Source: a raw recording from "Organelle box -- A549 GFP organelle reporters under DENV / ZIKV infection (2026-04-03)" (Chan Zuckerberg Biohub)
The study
Live A549 human lung adenocarcinoma cells, each well carrying one of six GFP-tagged organelle markers, were imaged in 3D every 6 h on a spinning-disk confocal in two uninfected wells, one Dengue virus well and one Zika virus well.

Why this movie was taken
It is one uninfected control field (well B5) among 14 control, 9 Dengue and 9 Zika fields with this marker, collected so that organelles can be compared with and without infection. It was not chosen for what it shows and may be uneventful. Left: GFP-tagged GOLGA2, a Golgi apparatus marker, as the archive's maximum projection, which may not span the whole cell depth; gamma 0.7, contrast fixed across the movies, brightest parts can saturate. Right: label-free phase of the same field, one plane. 0.352 µm per pixel. Four frames, at 0, 6, 12 and 18 h after the first; cells can move, divide or detach unseen between them. No correction for bleaching, drift or focus was added. Machine-predicted nucleus and membrane channels are not shown. Fields of one well may overlap and are not independent replicates.

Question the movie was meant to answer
Without virus, how do the GOLGA2 signal and the cells look over 18 h, and what, if anything, changes?

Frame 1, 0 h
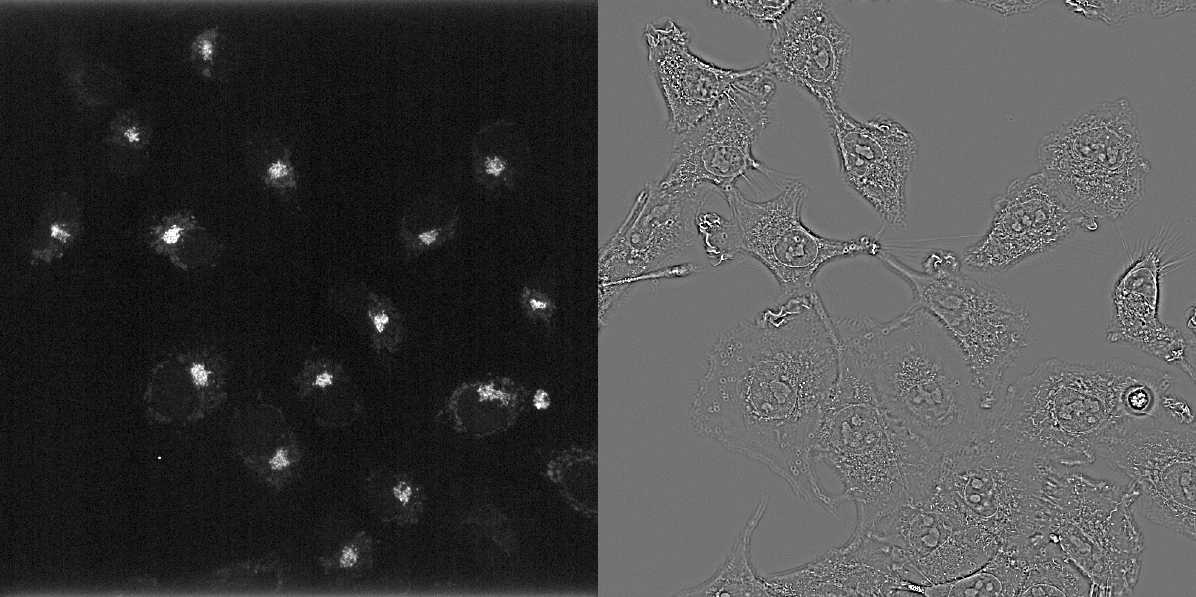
These uninfected A549 cells keep their Golgi as a single compact organelle beside the nucleus, the usual interphase arrangement. GOLGA2 (GM130) is a matrix protein on the cis-Golgi, where it helps tether cargo vesicles arriving from the ER and link stacks into a ribbon. In other work, dynein carries Golgi membranes along microtubules toward the centrosome, which gathers them there, and mitotic phosphorylation of GM130 contributes to ribbon disassembly. Dengue and Zika replicate on ER membranes and mature through the Golgi, so this field provides a baseline for Golgi shape, position and turnover without virus.

Most cells concentrate GOLGA2 in one lumpy juxtanuclear cluster, consistent with a folded ribbon, although individual stacks are not resolved. A weaker, mottled signal around several nuclei could be peripheral Golgi elements, tagged protein elsewhere in the cytoplasm, or autofluorescence. A few cells have little compact signal, perhaps because they express less tag or their Golgi lies outside the projected depth.

In phase, the cells are flat and adherent, with clear nucleoli, contacts with neighbours and thin processes or retraction fibres; none is clearly in mitosis. One small, rounded, GOLGA2-bright body sits against a spread cell and is probably a dying cell or fragment.

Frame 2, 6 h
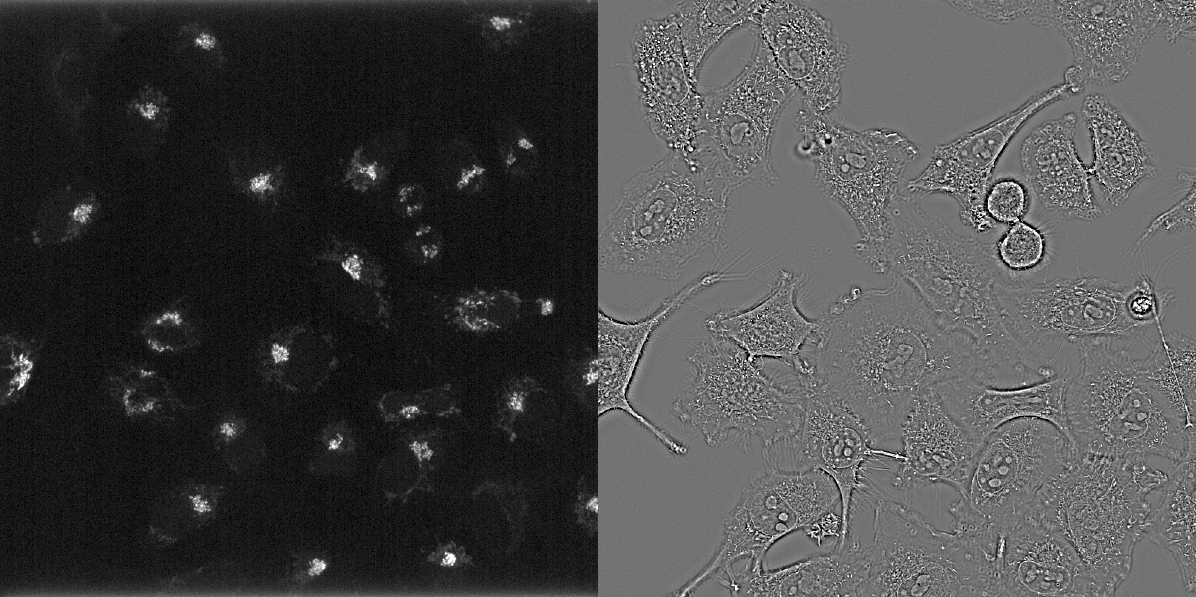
Several cells in this uninfected population have divided, and their daughters are rebuilding their Golgi. Two rounded cells touch, each with GOLGA2 in two small clumps, a weaker one toward its sister and a stronger one on the far side. This fits telophase or cytokinesis: in other mammalian cells, membranes regather as two ribbons on opposite sides of the new nucleus, the larger by the centrosome and the smaller near the midbody, which later fuse (PMC4679863). The breakdown itself fell between frames.

Two abutting spread cells elsewhere show the same mirror-image pattern on a larger scale, with GOLGA2 in separate arcs around each nucleus and the weaker arc facing the neighbour. Without clear nucleoli, they are probably sisters that have flattened before merging their clumps. Two small, flat cells beside the rounded pair are possibly a third pair; one still holds two unequal clumps.

The cell bearing the GOLGA2-bright rounded body, apparently the same one as at 0 h, has replaced its main cluster with pieces scattered around the nucleus. It remains spread, with visible nucleoli and no mirror-image neighbour, so division is an unlikely cause; G2 ribbon unlinking or stress are possible. Scattered Golgi therefore also occurs without virus.

Most other cells keep a compact juxtanuclear Golgi while shifting position. More cells occupy the field, probably through both division and migration.

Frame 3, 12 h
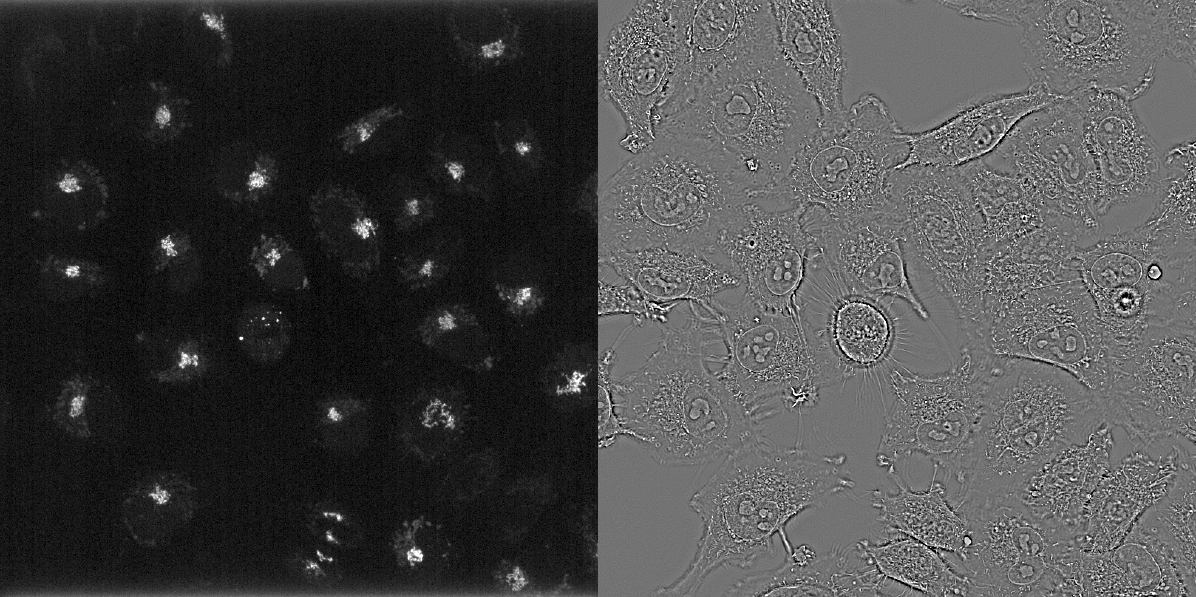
Another uninfected cell has entered mitosis and dismantled its Golgi: it has rounded up on radiating retraction fibres, shows no clear nucleus or nucleoli, and holds GOLGA2 only as a few bright puncta in a faint cytoplasmic haze. This fits prometaphase or metaphase. In other cells, CDK1 phosphorylation of GM130 weakens p115-dependent vesicle tethering (PMC6754406) while the ribbon and stacks come apart, allowing the fragments to be shared between daughters.

The earlier rounded pair has probably completed reassembly: where the sisters were, two flattened cells each hold one compact cluster, supporting merger of the twin clumps. Near the lower edge, two small adjacent cells carry GOLGA2 in short strips, one on each cell's side toward the other and one on the far side. This repeats the mirror-image twin pattern seen at 6 h, so they are probably new daughters that have flattened but not yet merged their Golgi.

The spread cell with scattered Golgi cannot be followed confidently. A compact signal now overlaps a rounded body there, so whether its ribbon recovered is unclear. One other spread cell has opened its Golgi into a loose, lacy ring about twice as broad as a typical cluster, and one at the field edge has an elongated, uneven Golgi; neither shows signs of division. Most other cells retain compact Golgi, and the layer has become more crowded.

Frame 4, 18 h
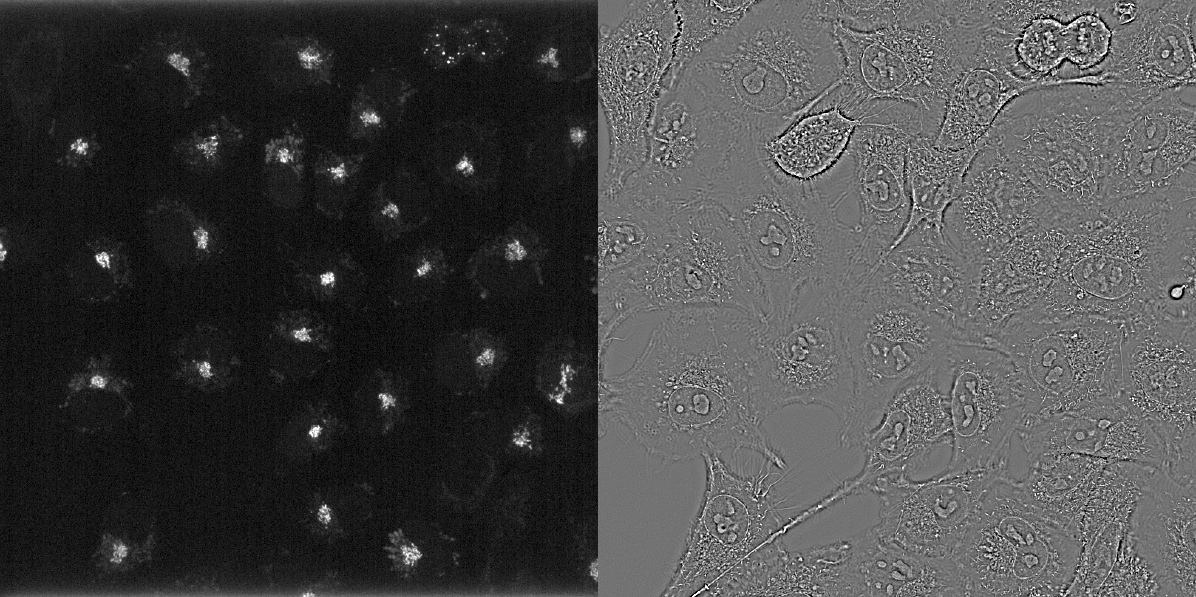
Another division is under way in this uninfected layer, at a stage earlier than the 6 h rounded pair. Near the upper edge, a rounded cell is pinched into two joined lobes, each with a dense bar in phase, probably its separated chromosomes, the two about 12 µm apart. GOLGA2 is spread as separate puncta through both lobes. This fits late anaphase or telophase: each forming daughter has received Golgi fragments, but they have mostly not yet gathered into clumps.

The 12 h mitotic cell is no longer rounded, and flat cells with compact Golgi occupy its surroundings. It probably divided and its daughters reassembled, though they cannot be identified. The separated strips near the lower edge are also gone, and a compact cluster lies close by, again suggesting ribbon repair within 6 h.

One contracted, thick-edged cell without visible nucleoli holds a looser, granular Golgi cluster, perhaps from early mitotic rounding or simple retraction. An elongated, broken-looking Golgi persists in a spread cell at nearly the same field-edge site as at 12 h, so it may be an interphase variant.

Elsewhere the Golgi remains compact and juxtanuclear, with no progressive loss of GOLGA2 signal. Over 18 h, most clear Golgi dispersal here accompanies or probably follows division, with a few spread cells as exceptions, so Golgi scattering in infected wells must be judged against cell-cycle stage and this background.

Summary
These uninfected A549 cells keep their Golgi as a compact juxtanuclear organelle, and they take it apart mainly to divide. GOLGA2 marks the cis-Golgi matrix; in other work, dynein gathers Golgi membranes near the centrosome, and mitotic CDK1 activity reversibly disperses them.

At 0 h nearly every labelled cell has one lumpy cluster. At 6 h a rounded sister pair carries two GOLGA2 clumps per cell, two abutting spread cells show the same mirror-image pattern, and a spread cell beside a rounded body has scattered Golgi. By 12 h, flat cells with single clusters occupy the rounded pair's site, another cell has rounded up with only puncta and haze, and two small neighbours near the lower edge hold twin strips. At 18 h a dividing cell near the upper edge has puncta in both lobes, while compact Golgi occupy the sites of the earlier divisions. Clear compact clusters rise from roughly 15 to 27 and cell cover from about half to over four fifths of the field, through division plus probable spreading and migration, since cells also cross the field edges.

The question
Without virus, most interphase cells retain a compact juxtanuclear Golgi in all four frames; its typical spread stays near 2 µm (root-mean-square radius). Signal per Golgi dips by about a quarter at 6 h and then levels off, with no progressive loss. Two other control fields dip similarly, so the dip is no sign of damage particular to this field. The layer becomes more crowded and most cells stay spread. The clearest changes are division-related dispersal and probable reassembly: twin clumps at 6 and 12 h, puncta at 12 h, and puncta in two forming daughters at 18 h. Scattering at 6 h, a lacy Golgi at 12 h and an elongated one at 12 and 18 h, all in spread cells, show that a loose Golgi is not exclusively mitotic.

The movie answers this partly. It shows the baseline appearance clearly, but 6 h gaps prevent secure lineage tracking and hide the transitions. One field cannot give rates or establish a difference from infected cells.

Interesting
1. Daughters may rebuild the Golgi in stages: puncta (18 h), twin clumps (the rounded pair and a spread pair at 6 h, the lower-edge pair at 12 h), then one cluster (12 h, at the rounded pair's site). In both 6 h pairs the clump facing the sister is the weaker, matching the small midbody-side ribbon that fuses with a larger centrosomal one in other cells (PMC4679863). That review places fusion during cytokinesis; here twin clumps seem to persist after flattening, so merger may come later in A549. The order is assembled from different cells, so confidence is moderate. Imaging every few minutes with DNA and centrosome markers would test it, as would blocking dynein after anaphase.

2. The spread cell beside the GOLGA2-bright rounded body goes from a main cluster with peripheral pieces (0 h) to scattered Golgi (6 h). Contact with, or engulfment of, a dying neighbour might disturb its ribbon, but G2 unlinking or unrelated stress could too; the body's signal could also be partly autofluorescence. Confidence in the scattering is good; in a link, low. Volumetric membrane imaging with apoptosis and lysosome markers, plus added apoptotic cells, would test it.

3. A cell at the right edge has an elongated, broken-looking Golgi at 12 h, and one at nearly the same site does at 18 h; both carry about 1.7 to 1.8 times the typical GOLGA2 signal. If it is the same cell, this may be a lasting interphase variant, perhaps from polyploidy, extra centrosomes or tag level. Confidence is low to moderate. Continuous tracking with DNA content, centrosome number and untagged Golgi staining would distinguish these.

